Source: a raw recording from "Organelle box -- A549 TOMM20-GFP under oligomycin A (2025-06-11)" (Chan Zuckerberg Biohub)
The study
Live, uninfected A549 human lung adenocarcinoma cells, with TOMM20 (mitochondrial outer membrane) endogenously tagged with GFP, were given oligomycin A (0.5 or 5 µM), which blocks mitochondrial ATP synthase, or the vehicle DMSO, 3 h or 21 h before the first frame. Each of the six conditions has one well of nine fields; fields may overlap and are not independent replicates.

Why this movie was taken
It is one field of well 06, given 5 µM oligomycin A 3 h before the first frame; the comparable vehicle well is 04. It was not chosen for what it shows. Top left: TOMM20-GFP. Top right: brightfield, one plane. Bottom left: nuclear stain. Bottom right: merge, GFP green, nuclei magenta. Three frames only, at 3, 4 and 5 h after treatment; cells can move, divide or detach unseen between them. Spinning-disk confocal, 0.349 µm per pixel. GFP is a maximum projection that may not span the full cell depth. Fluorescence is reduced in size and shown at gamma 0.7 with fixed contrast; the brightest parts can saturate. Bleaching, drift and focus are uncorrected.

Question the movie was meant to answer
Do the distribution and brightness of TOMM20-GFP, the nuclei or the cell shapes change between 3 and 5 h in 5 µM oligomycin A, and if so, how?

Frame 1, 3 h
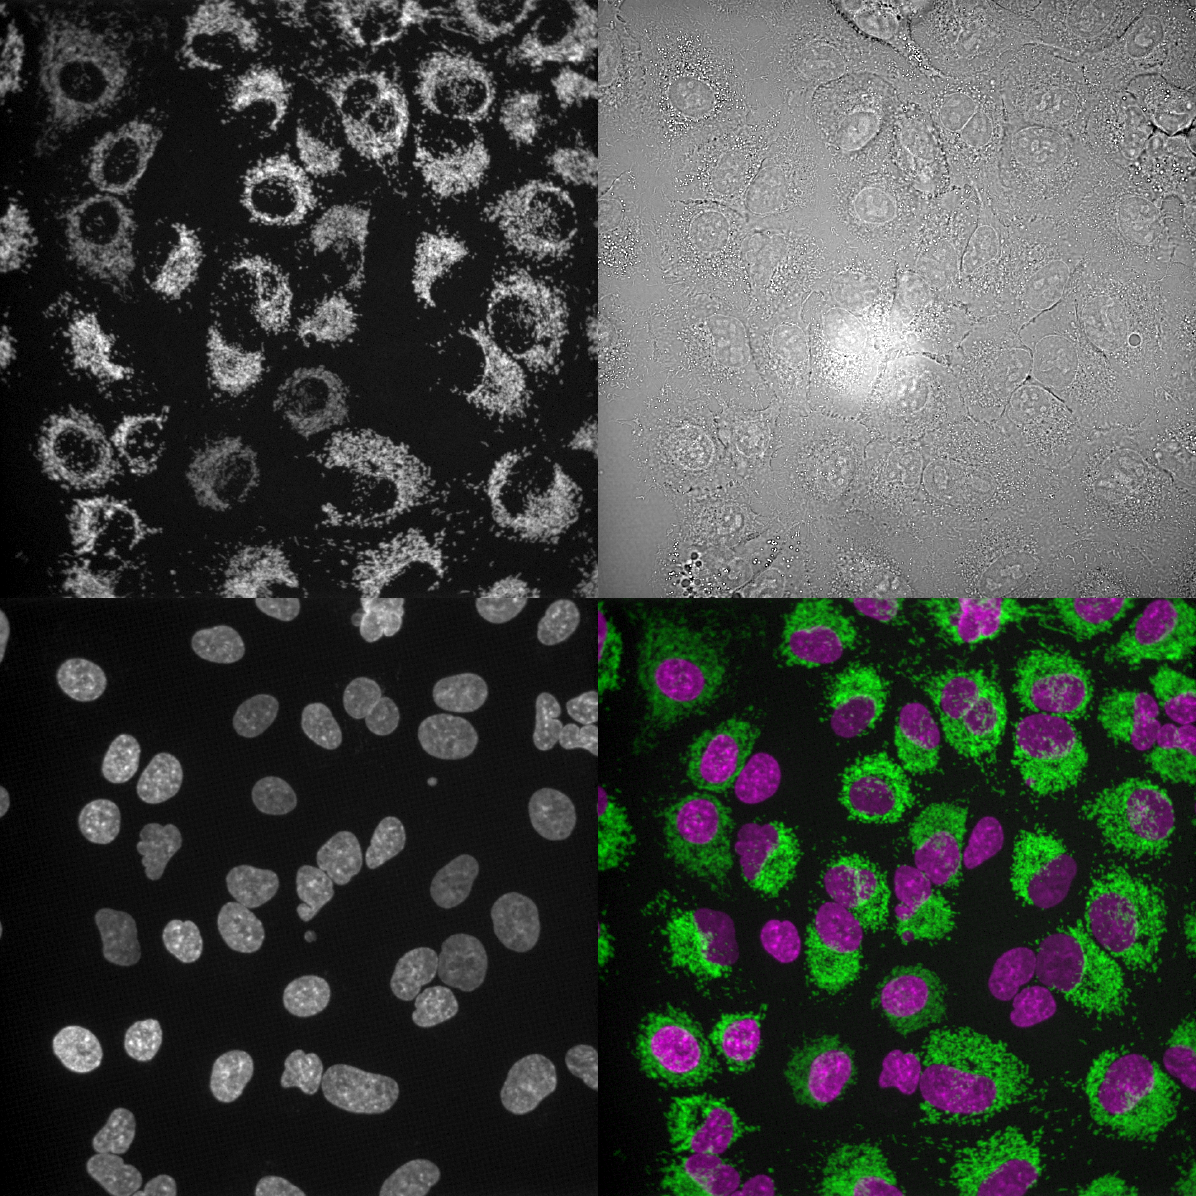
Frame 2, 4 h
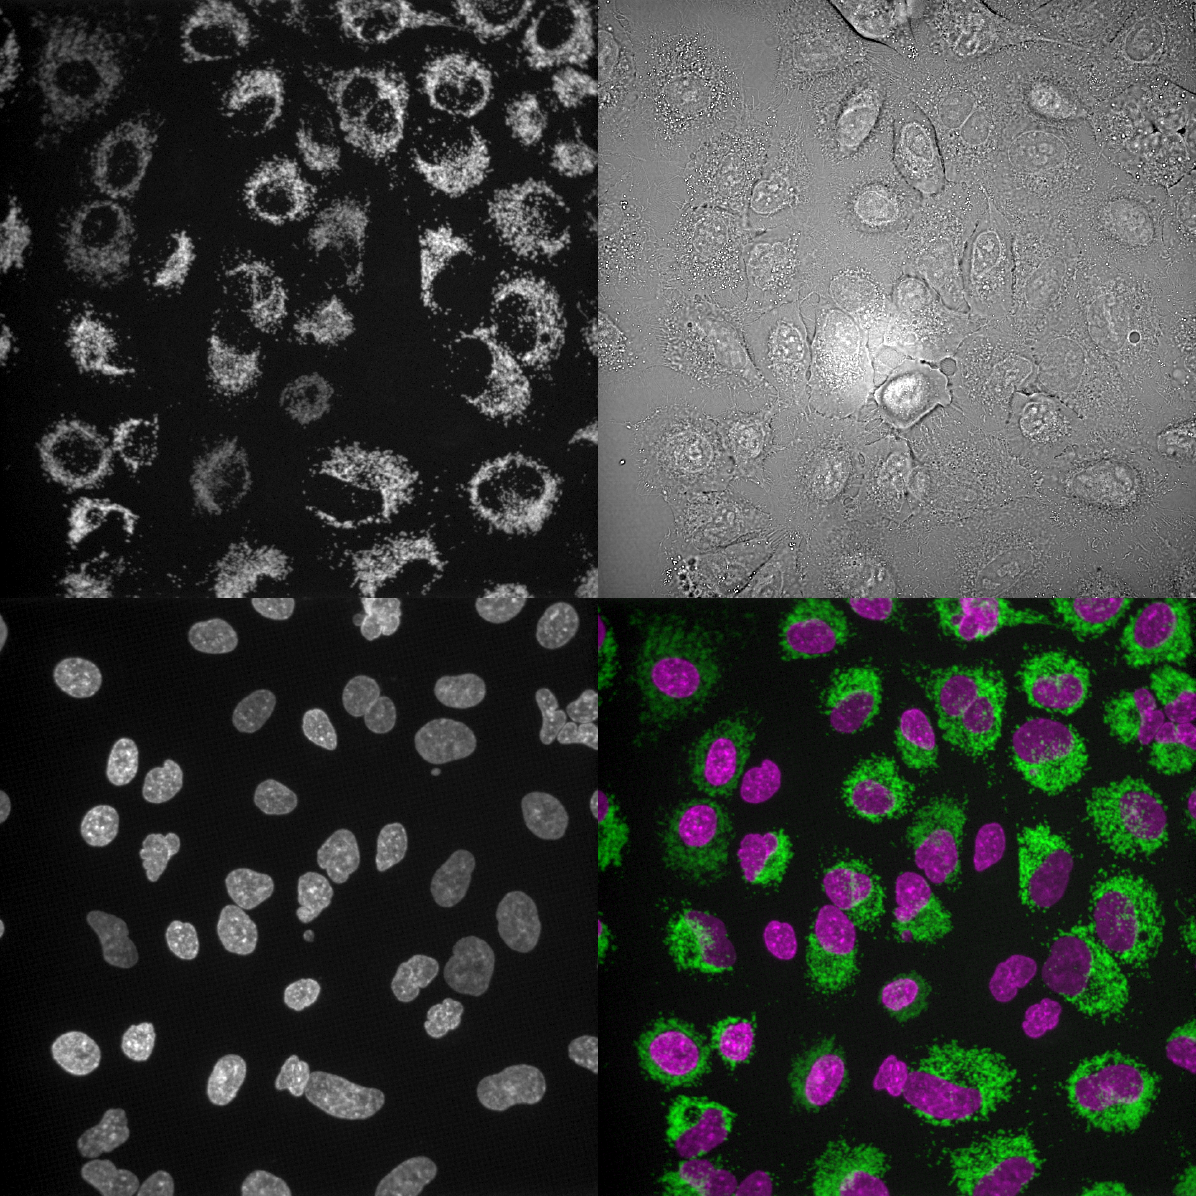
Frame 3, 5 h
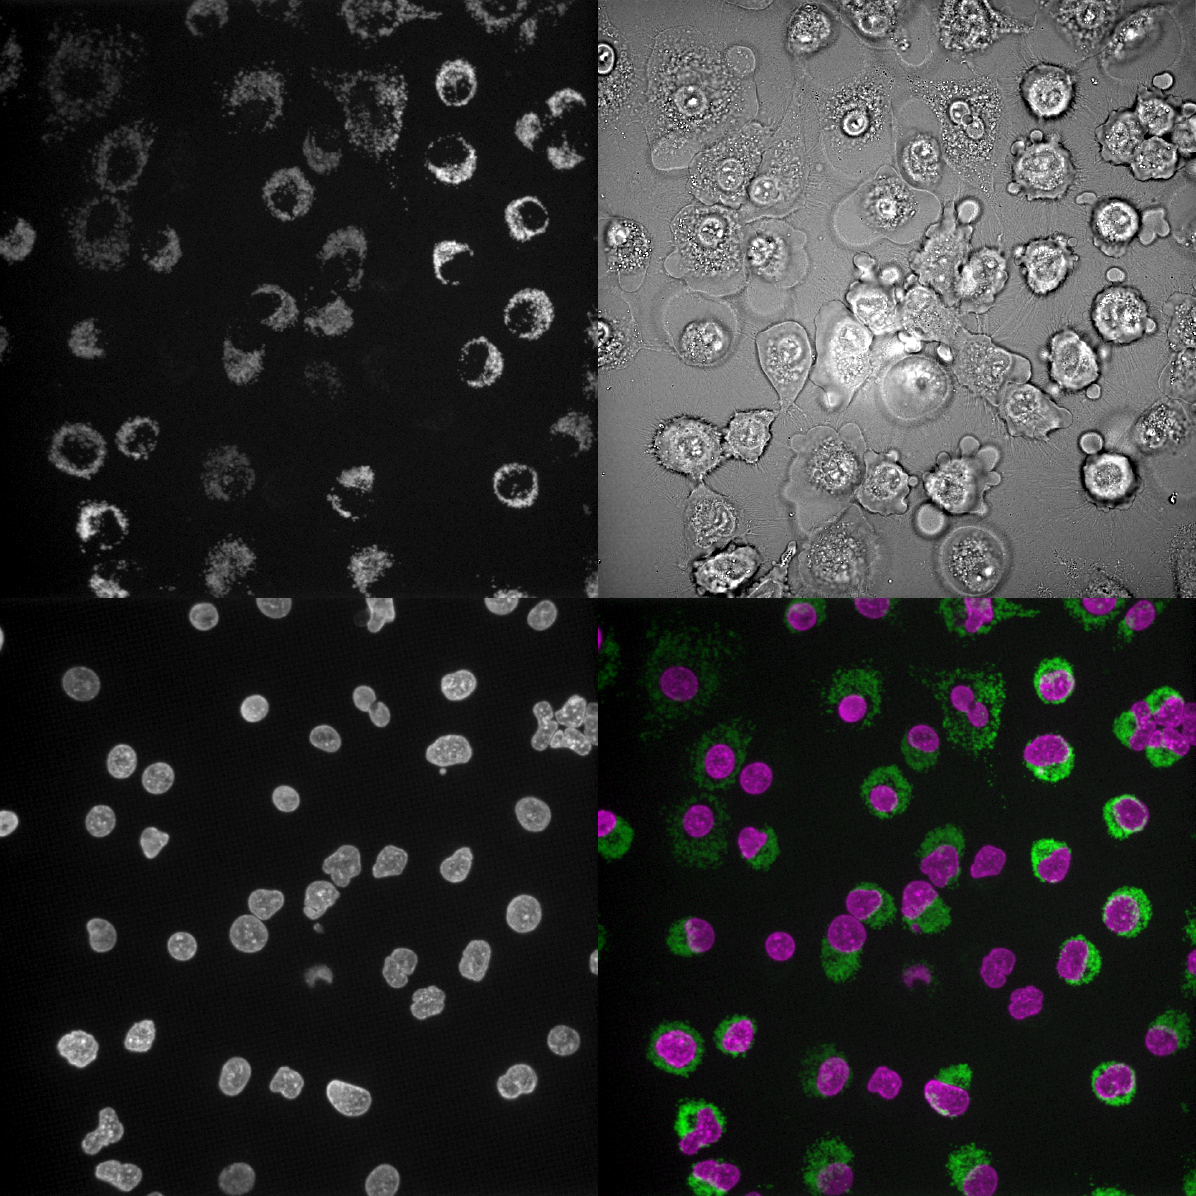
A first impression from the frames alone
Scattered mitochondria suggest many ballooned cells never passed through full contraction. The frames show that several cells with clear balloons at 5 h keep TOMM20 spread over roughly the territory it covered at 4 h, with separate outlying grains. Contracted cells pack TOMM20 into a tight collar. Mitochondria are unlikely to be drawn into a collar and then re-scattered to similar places within an hour in energy-starved cells. The mitochondrial footprint therefore works as a record of past shape, and it suggests direct ballooning without prior contraction. The central cell, which retracted at 4 h and was swollen at 5 h, took the other order, so there may be at least two routes to swelling. This weakens a single contraction-then-balloon sequence as the rule for the field.

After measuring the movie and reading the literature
Some ballooned cells kept their mitochondria spread
In oligomycin-treated lung cancer cells, about a third of the 34 ballooned cells scored kept their mitochondria spread over much of their earlier territory, so these probably never gathered them fully inward, but most ballooned cells did shrink their mitochondrial area and the hour in between was not filmed.

The deciding test, fast imaging between 4 and 5 h, cannot be done with three hourly frames. What can be said is narrower than the first reader's claim.

By 5 h the field holds rounded dark-rimmed cells with collared mitochondria, and pale ballooned cells. In 6 of 10 scored ballooned cells the TOMM20 territory was not much reduced between 3 and 4 h or 4 and 5 h. Ballooned cells kept a median 0.88 of their 4 h area and contracted cells 0.46, at every threshold tried, without drift. A brightfield rim score that ignores my labels agrees here. So the observation is real in this movie, although the twin-nucleus cell's own balloon is unclear.

It does not generalise well. In sister field 002002, 4 of 12 ballooned cells pass the same test and in 000001 none of 12, giving 10 of 34. The rim score shows no relation in either sister. Within this field several ballooned cells had gathered or shifted mitochondria.

Matching individual mitochondria gives the firmest evidence, but for one cell. Main cell 9 shows the same grains at 4 and 5 h (0.46 against 0.24 for flipped controls) with an unreduced footprint, so collapse and exact re-spreading is hardly credible. Two cells in 002002 match even better, but by 4 h they had already fallen to 0.68 and 0.75 of their 3 h area, one visibly retracted. They show partial retraction followed by arrest or ballooning. Two neighbours there were strongly retracted at 4 h and ballooned at 5 h.

I conclude that a full mitochondrial collar is not a required step before ballooning, while retraction to some degree often comes first. Whether these are separate routes or one path cut short at different times is untested. TOMM20 marks the cell body, so early withdrawal of the thin edge would be missed. The maximum projection flattens height, and may exaggerate the area loss of rounded cells. My labels were not blind and cut-offs were chosen afterwards.

Cause is also untested. The opened vehicle field contracts by 5 h (0.53), so imaging stress probably contributes. Retained territory alone is not a sign of ballooning: all 6 cells scored at 0.5 uM kept theirs without balloons. Balloons were evident only at 5 uM, from one well.

There is no source paper. The nearest paper opened, a review of ATP depletion and oncosis (PMC3513597), already explains direct blebbing and swelling as membrane attachment weakens. What remains new is the use of the mitochondrial footprint to show that neighbouring ballooned cells had different earlier shapes.

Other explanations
1. Partial retraction first, mostly of the cell edge, with little movement of mitochondria. For: cells 17 and 21 of 002002 show it; TOMM20 does not mark the edge. Against: none decisive. About 0.45 for the retained cells as a group.
2. One path, different timing or severity: retained cells die and are arrested in place earlier. For: small phase-bright nuclei; fixed grains. Against: nuclear shrinkage is the same in contracted cells (0.60 and 0.62). About 0.5; compatible with rival 1.
3. Collapse then re-spreading. Against: cell 9's matching grains; retained territory in the others. Not excluded for the 9 other strictly retained cells, since their grains do not match clearly. About 0.1.
4. Projection, threshold or focus artefact. The maximum projection flattens a rounded cell and may miss raised mitochondria, so part of the area difference could be height rather than spread; no z data are here to test it. Per-cell thresholds, three cut-offs and cell 9's fine pattern argue against it as the whole cause. About 0.1.
5. Imaging stress drives contraction: the one opened 3 h vehicle field contracts too (area45 0.53, n=18), so the contraction arm cannot be credited to oligomycin. About 0.5 as a contributor.

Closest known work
PMC3513597 (passages opened), nearest: review of ATP depletion and oncosis. Same: weakened membrane-cytoskeleton attachment and pressure produce blebs and swelling; the passages read require no prior contraction. Differs: no oligomycin-treated A549 series and no mitochondrial footprint. Left as new: only the per-cell footprint comparison and the mixture of prior shapes.
PMC4109319 (passages opened): QC2-treated hepatocellular carcinoma cells bleb, then swell (oncosis). Differs: agent, cell type, no TOMM20 map.
PMC8425930 (not opened, abstract): light-activated oncosis, relevant to imaging stress.
PMC11322923 (not opened, abstract): oncosis with nuclear swelling; here nuclei shrink.

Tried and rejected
Claim that three cells with frozen grains skipped contraction: withdrawn for two (17, 21 of 002002), which had retracted partly by 4 h.
Grain matching as a general test: margin over the best flipped/rotated control >=0.2 in 3 of 34 ballooned and 0 of 20 contracted cells, 0 of 18 vehicle, 0 of 6 at 0.5 uM, but 2 of 24 unclassified cells in 002000. At the looser 0.08 margin, 6 of 34 ballooned and 2 of 20 contracted cells pass, so it is not used (one, B29 of 000001, has 0.40 against 0.21 at a large shift). An earlier version with looser overlap gave medians near control in the main field (0.26 against 0.23).
Label-independent rim score: significant only in the main field.
Total GFP does not separate classes in the main field (0.43, 0.44), nor does nuclear area (0.60, 0.62).
Main cells 30, 33 and cell 5 of 002002 gave unreliable footprints: in the a check medians, not in the tallies. Retraction fibres seen but not scored.

